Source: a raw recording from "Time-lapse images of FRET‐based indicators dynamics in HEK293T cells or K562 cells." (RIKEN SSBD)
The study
Clustered protocadherins are cell-surface adhesion proteins involved in neuronal self-recognition. Two separately transfected HEK293T populations, carrying a FRET donor or acceptor in the protocadherin ectodomain, were mixed and imaged 24 h later. The collection compares original with optimized linkers, and matched with mismatched protocadherin pairs.

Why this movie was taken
It is one recording of a matched pair with optimized linkers. Both cells express a mouse chimera (γB2 with EC2-EC3 from γA3) lacking the intracellular domain: one with mTurquoise2 in EC1, the other with Venus in EC5. Top, cyan: donor (405 nm excitation). Bottom, yellow: acceptor excited directly at 515 nm, not a FRET channel. Both show the same 27.6 x 7.2 µm field, one confocal plane (0.046 µm per displayed pixel). 60 frames, about 1.06 s apart, 0 to 62.7 s. Between frames 10 (9.5 s) and 11 (10.7 s) a 515 nm pulse was aimed at an undrawn 2.8 µm circle, about 36% from the left and 38% from the top of each panel, to bleach Venus. Donor brightening there would indicate FRET. Lightly smoothed; contrast fixed separately per channel; no drift or fading correction; brightest pixels saturate.

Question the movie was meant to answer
Does donor or acceptor signal at the targeted part of the contact change after the pulse, and how does it compare with the rest of the contact over the minute?

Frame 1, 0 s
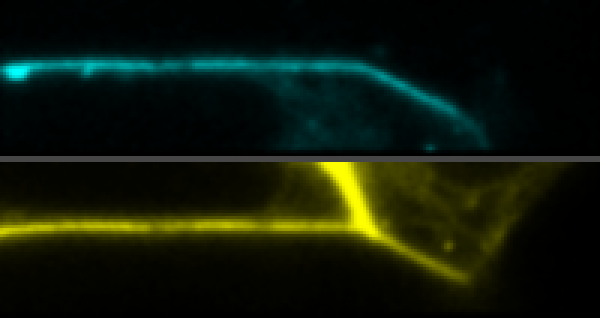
Two populations of HEK293T cells have met and, probably through protocadherin adhesion, built a shared contact. Matched clustered protocadherins are known to bind across the gap as antiparallel dimers, EC1 against EC4 and EC2 against EC3. That should bring mTurquoise2 in EC1 of one cell close to Venus in EC5 of its partner. Because each cell makes only one fluorophore, any FRET must cross the contact. If donors are giving energy to Venus, bleaching Venus should brighten them there; later Venus recovery would report exchange with unbleached molecules.

The contact is already mature before the pulse: mTurquoise2 and Venus follow the same narrow line, showing accumulation from both sides, though co-accumulation alone does not prove binding or FRET. The donor cell lies below, with faint signal inside it, probably protein in the secretory pathway beside an unlabelled nucleus. Two Venus cells apparently sit above and meet each other along the very bright Venus border that has no donor counterpart, where both membranes carry Venus. The intended target lies on the donor–Venus contact, well to the left of this three-cell junction. A bright donor spot at the far left lacks matching Venus, so it is probably donor-cell vesicle or folded membrane.

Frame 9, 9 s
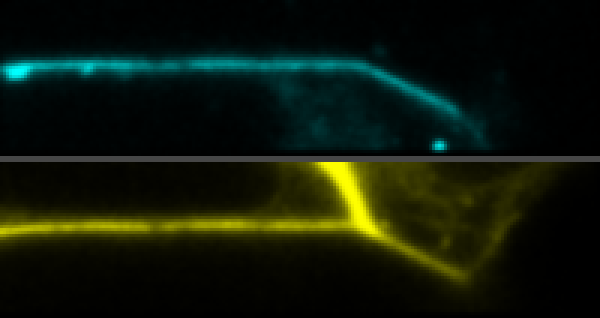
The contact holds steady through these 9 s of baseline. mTurquoise2 and Venus stay on the same line with no evident local gain or loss, and a small dim gap in the Venus line, left of the target, stays in place. This suggests the adhesive layer reorganises little over seconds, though an unchanged line could also hide molecules swapping one for one. A later step confined to the target could therefore be credited to the pulse rather than to ongoing contact remodelling.

Trafficking continues around this stable contact. In the donor cell, an mTurquoise2 punctum enters the imaged strip from below, approaches the right arm of the contact by 3–4 s, then retreats by 7–9 s. This back-and-forth over well under a micrometre fits a tethered or confined endosome or secretory vesicle, and it does not visibly fuse with the membrane. A Venus punctum in the right-hand Venus cell dims, probably by drifting out of the confocal plane.

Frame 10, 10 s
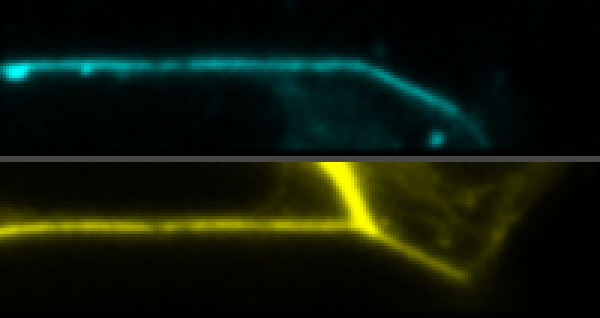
The contact enters the pulse essentially unchanged: this is the last baseline frame, before the 515 nm exposure. At the target, Venus still forms an unbroken line and mTurquoise2 matches its previous level within flicker, so there is neither acceptor loss nor donor brightening yet. The small Venus gap left of the target also persists. This frame is therefore the immediate reference: a FRET response should appear next as lower Venus with higher mTurquoise2, confined to the target, while the rest of the contact serves as the control.

Inside the donor cell, the mTurquoise2 punctum has reversed again, moving roughly 0.3 µm back toward the right arm of the contact in about a second, and it looks dimmer. That supports the earlier idea of a confined vesicle jittering near the membrane; the dimming is probably a slight shift in focus, since it stays separate from the contact and shows no sign of fusion.

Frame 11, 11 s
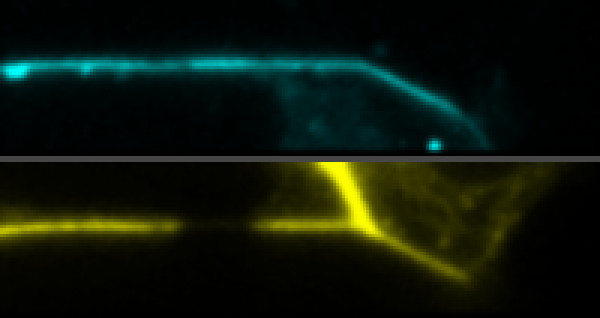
At the target, mTurquoise2 donors have probably stopped passing energy across the cell gap, because their Venus acceptors are gone. After the pulse, Venus falls to about a tenth of its earlier level over roughly 2.6 µm of contact, within a dimmed stretch about 3.8 µm wide at half depth. Over nearly the same stretch, about 3.5 µm, mTurquoise2 brightens by about a quarter, while the contact on either side changes by about 3% or less. Opposite, colocalised changes are what donor dequenching predicts, and they fit matched protocadherins holding EC1 of one cell near EC5 of its partner. A bleached-Venus product, or direct brightening of the donor by yellow-exciting light as reported for CFP and Cerulean (PMC3072413), could mimic this. However, in two mismatched recordings from this collection, similar Venus loss raised the donor by only about 1–4%. The unchanged flanks argue against a focus shift.

The donor protein itself has not been lost, so the adhesive layer probably remains in place with dark Venus. The gap is wider than the 2.8 µm target, and its right edge grades over about 0.8 µm, probably from stray pulse light; exchange during the pulse cannot be ruled out.

The donor-cell vesicle retreats again and regains brightness, consistent with its earlier dimming being a focus change.

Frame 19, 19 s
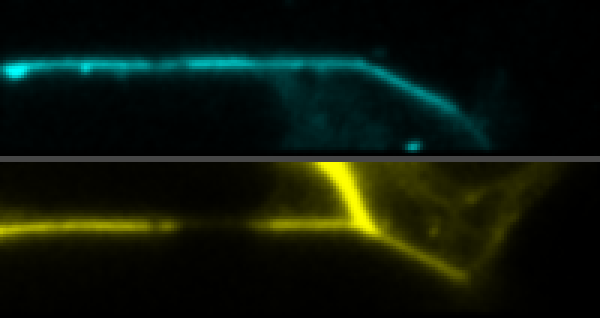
The contact holds its altered state: about 8 s after the pulse, Venus at the target is still low and mTurquoise2 there is still about a quarter above its earlier level. This persistence argues against a passing flicker or focus change and fits donors that stay dequenched. Target Venus has crept from about 9% to 14% of its pre-pulse level, at a similar rate across the middle of the gap, and then nearly levelled. This could be a small mobile pool, or Venus recovering from a reversible dark state, as fluorescent proteins can (PMC4169462). Most of the protein has not exchanged, probably because it is held in trans and cis assemblies. These chimeras lack the intracellular domain, so anchorage through that domain cannot explain the immobility; in HEK293 contacts, γB4 lacking it forms ordered zigzag arrays (PMC11830823).

Just left of the bleached stretch, a narrow Venus notch is clearer because the pulse dimmed the line around it. mTurquoise2 is also weak nearby, as it was before the pulse, perhaps a local break in the adhesive layer.

The donor-cell vesicle lingers until about 15 s, then travels roughly 1 µm in 4 s, away from the contact's right arm, while dimming. This sustained run weakens the tethered-vesicle idea and suggests intermittent cytoskeletal transport.

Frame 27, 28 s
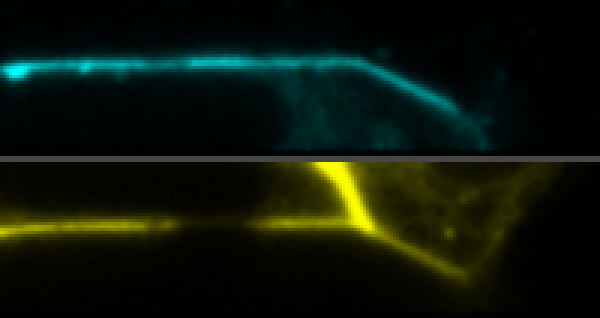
The contact is still locked in its post-pulse state about 17 s after bleaching, so most Venus protocadherins here exchange very slowly. Target Venus has stayed at about 14–15% of its earlier level since 20 s and its bright flanks have hardly advanced, whereas a freely diffusing membrane protein, at speeds typical of other cells, would by now have blurred much of a gap nearly 4 µm wide. mTurquoise2 also stays brighter over the target. Fresh donors arriving there would still meet dark Venus, so this brightening mainly shows that working acceptors have not returned; it does not show that the donors themselves are immobile.

Just left of the gap, mTurquoise2 remains about a third weaker than along the neighbouring line, much as it was before the pulse, so a sparsely filled spot in the adhesive layer remains possible.

The donor-cell vesicle dims at 20 s, reappears at 21 s and is lost by 24 s, probably leaving the plane or strip, with no sign of fusion. In the right-hand Venus cell, a punctum lingers until about 22 s, then travels roughly 0.8 µm away from the three-cell junction, so vesicle traffic continues beside a nearly static adhesive layer.

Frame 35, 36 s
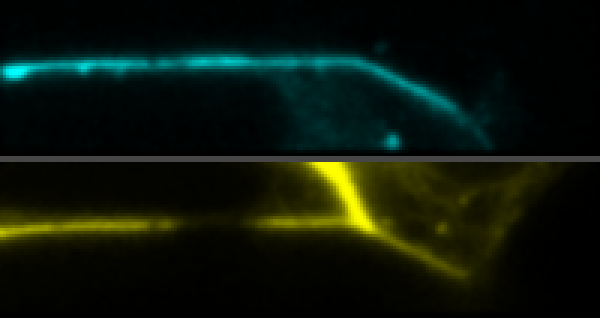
The adhesive layer still has not mixed across the bleached stretch: about 25 s after the pulse, target Venus remains at about a seventh of its earlier level and the gap keeps its width. mTurquoise2 also stays brighter there than on either side, as expected if its nearby acceptors remain dark. Assembly in trans and cis probably holds the Venus protocadherins in place, but the movie cannot separate this from a small exchangeable pool along the contact. The layer is not motionless: since about 20 s the three-cell junction has crept toward the target, about 0.3 µm in all, and the contact beside the target has shifted about 0.1–0.3 µm the same way.

Just left of the target, the donor line stays weak beside the Venus notch. That lasting deficit keeps open a sparsely filled spot in the layer.

Deeper in the donor cell, a faint mTurquoise2 haze gives way at 33 s to a compact punctum that stays bright through 36 s, probably a vesicle entering focus, perhaps the one lost earlier. It sits 2–3 µm from the contact, so it is not delivering protein there. The right-hand Venus punctum drifts about 0.3 µm back toward the three-cell junction, without reaching it.

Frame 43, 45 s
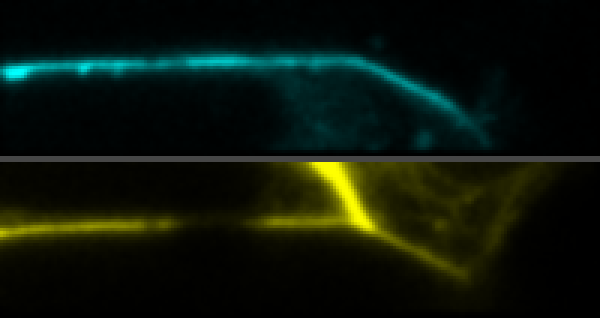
The adhesive layer keeps its bleached patch almost intact about 35 s after the pulse, so little unbleached Venus protocadherin has entered it. Both gap edges stay where they were since 36 s, target Venus remains low, and mTurquoise2 is still brighter there than on either side. Its failure to fall back as Venus stays dark still fits donor dequenching; a stable bleached-Venus product would look the same here, but the mismatched recordings showed little sign of one. Slow exchange probably reflects many weak trans and cis bonds acting together.

The donor-cell vesicle barely moves until 39 s, then jumps about 0.9 µm in roughly a second toward the cell's right side, pauses, and by 44 s advances about 0.4 µm further and then steps as far toward the contact. This run-and-pause pattern supports intermittent motor-driven transport. The vesicle dims after the first run, probably by leaving focus, and comes no closer than about 1.4 µm to the contact, so it delivers nothing visible there. The right-hand Venus punctum stays roughly in place and fades.

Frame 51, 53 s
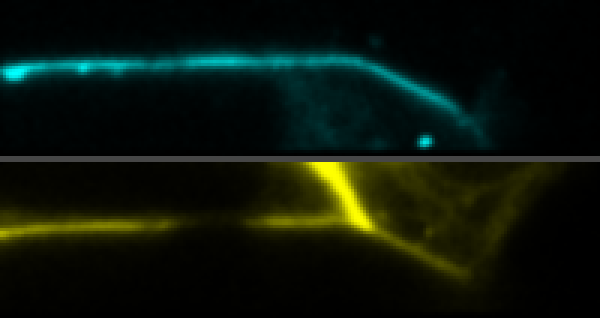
The adhesive layer still keeps its bleached patch about 42 s after the pulse, so Venus protocadherin exchange remains slow compared with the minute being watched. Target Venus stays low. The gap's right edge now lies about 0.1 µm further in than just after the pulse, but its left edge has shifted the same way by about 0.2 µm and the gap is no narrower. The patch is therefore being carried along with the creeping contact rather than filling in. mTurquoise2 remains brighter there than on either side, as expected if most nearby acceptors are still dark.

In the donor cell, the dim mTurquoise2 vesicle becomes compact and bright at 48 s in almost the same place, which supports the idea that it had only left focus. It then stays within about 0.4 µm, stepping toward the contact by 52 s and partly back, so it has switched from runs to local jitter. It remains 1.5–1.9 µm from the membrane, with no delivery visible.

The right-hand Venus punctum moves about 0.5 µm toward the contact's right arm by 49 s, then lingers about 1 µm from it without merging.

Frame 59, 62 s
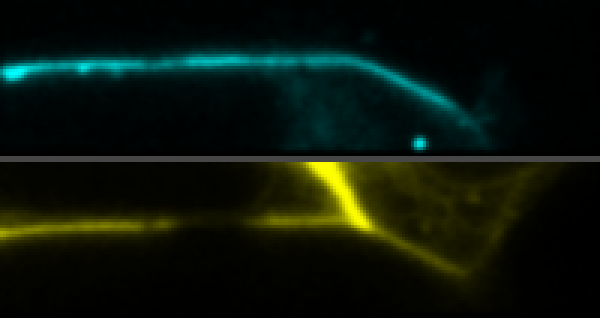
The adhesive layer ends the minute with its bleached patch essentially intact: about 52 s after the pulse, target Venus is still about a seventh of its original level and mTurquoise2 there remains brighter than on either side. The gap is as wide as it was just after the pulse, about 3.8 µm, so its small sideways shift reflects movement of the contact rather than Venus filling the patch. Flank Venus has faded by about a third, so the steady target signal hides a slight relative gain, consistent with a small exchangeable or photorecovering fraction.

Over the whole movie, the donor rise appeared with Venus loss, stayed at the target and persisted while Venus remained dark. This best fits FRET across the cell gap between matched protocadherins, held in an assembly that exchanges very slowly. This recording alone cannot show that the effect depends on matching, but two mismatched recordings from the same collection lacked a comparable donor rise.

The donor-cell vesicle keeps jittering within about 0.4 µm, 1.5–2 µm from the contact, so its confined phase continues. The Venus punctum near the contact's right arm fades at about 58 s without visibly merging, probably leaving focus.

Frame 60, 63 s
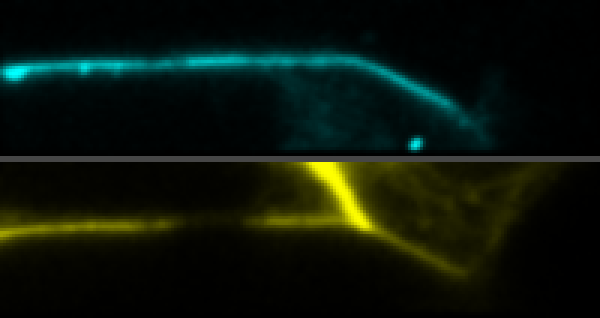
The contact does not visibly change in this last second, so the movie ends with the adhesive layer still holding its bleached patch about 52 s after the pulse. Unbleached Venus remains scarce at the target, although the bleached protocadherins are probably still there, and mTurquoise2 stays brighter there than on the contact immediately beside it. Neither edge of the Venus gap moves measurably from the previous frame, so there is no sign that unbleached protein is arriving. Exchange of most Venus protein therefore probably takes well over a minute. Whether the donor side is equally slow stays unknown, because no mTurquoise2 was deliberately bleached.

The donor-cell vesicle shifts only about 0.2 µm and stays clear of the membrane, continuing its confined jitter. In the right-hand Venus cell, faint internal signal varies without a traceable movement.

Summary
Matched protocadherin chimeras from neighbouring HEK293T cells gather into a shared contact, where known antiparallel binding should bring mTurquoise2 in EC1 near Venus in EC5. Both proteins lined the same contact from 0 s. Venus was about half as bright or less on the right-hand Venus cell's free edge, and mTurquoise2 was similarly weaker along the donor membrane beyond the contact's tip, as expected if partners trap each other. The baseline was stable to 10 s apart from slight even Venus fading. By 11 s, bleaching had removed about 90% of Venus along roughly 2.6 µm (3.8 µm wide at half depth), and mTurquoise2 brightened by about a quarter over about 3.5 µm. This fits donors losing their acceptors across the cell gap.

Target Venus crept from about 9% to 14% by 19 s and then stayed level to 63 s, so little unbleached protein entered. Because the chimeras lack the intracellular domain, trans and cis ectodomain bonds probably slow this exchange; γB4 lacking that domain forms ordered zigzag arrays at HEK293 contacts (PMC11830823). Donor mobility was not tested. Meanwhile the three-cell junction crept sideways by roughly 0.4 µm, and a donor-cell vesicle alternated runs and jitter without visibly delivering protein to the contact.

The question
Yes, both signals changed. Between 10 and 11 s, target Venus fell to about a tenth and mTurquoise2 rose by about 25%, while donor on the flanks changed by about 3% or less. At 28, 53 and 63 s, Venus remained low and the donor about 25% above its baseline.

The movie answers the question clearly for the local response and partly for its cause. The target donor was already slightly brighter than adjacent stretches at 0 s, so the step at 11 s is stronger evidence than later brightness alone. Flank Venus faded gradually by about a third, probably from imaging, while flank donor crept up by about 5%; this would fit slow loss of acceptors there, but drift or focus could also do it. There is no mismatched control within this recording. In two mismatched recordings from the same collection, similar Venus loss raised the donor by only about 1–4%, against 13–16% in two other matched ones. That makes FRET the best explanation and leaves little room for a bleaching product.

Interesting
1. The three-cell junction moved about 0.4 µm toward the target while the contact's far right tip stayed nearly fixed. The Venus gap shifted the same way by only about 0.2 µm without narrowing, donor features next to the junction moved about 0.3 µm, and those near the far left under 0.1 µm. The layer may therefore slide and compact along the contact with little exchange. I am fairly sure of the junction movement, less of the mechanism; bleaching several stripes and tracking their spacing would test it.

2. A faint mTurquoise2 spot sits in the region of the right-hand Venus cell, near the Venus–Venus border, through the whole movie, dimmer by 63 s. It stays close to that border as the border shifts, moving roughly 0.7 µm. It could be donor protein internalised with bound partners, or a thin donor-cell protrusion. Confidence is low; z-stacks, membrane dyes and endocytosis blockers would help.

3. A Venus notch just left of the target coincides with donor signal about a third weaker than its neighbours, both before the pulse and throughout. It may be a break in the adhesive assembly. Confidence is low to moderate; super-resolution or correlative electron microscopy could show whether the membranes separate there.

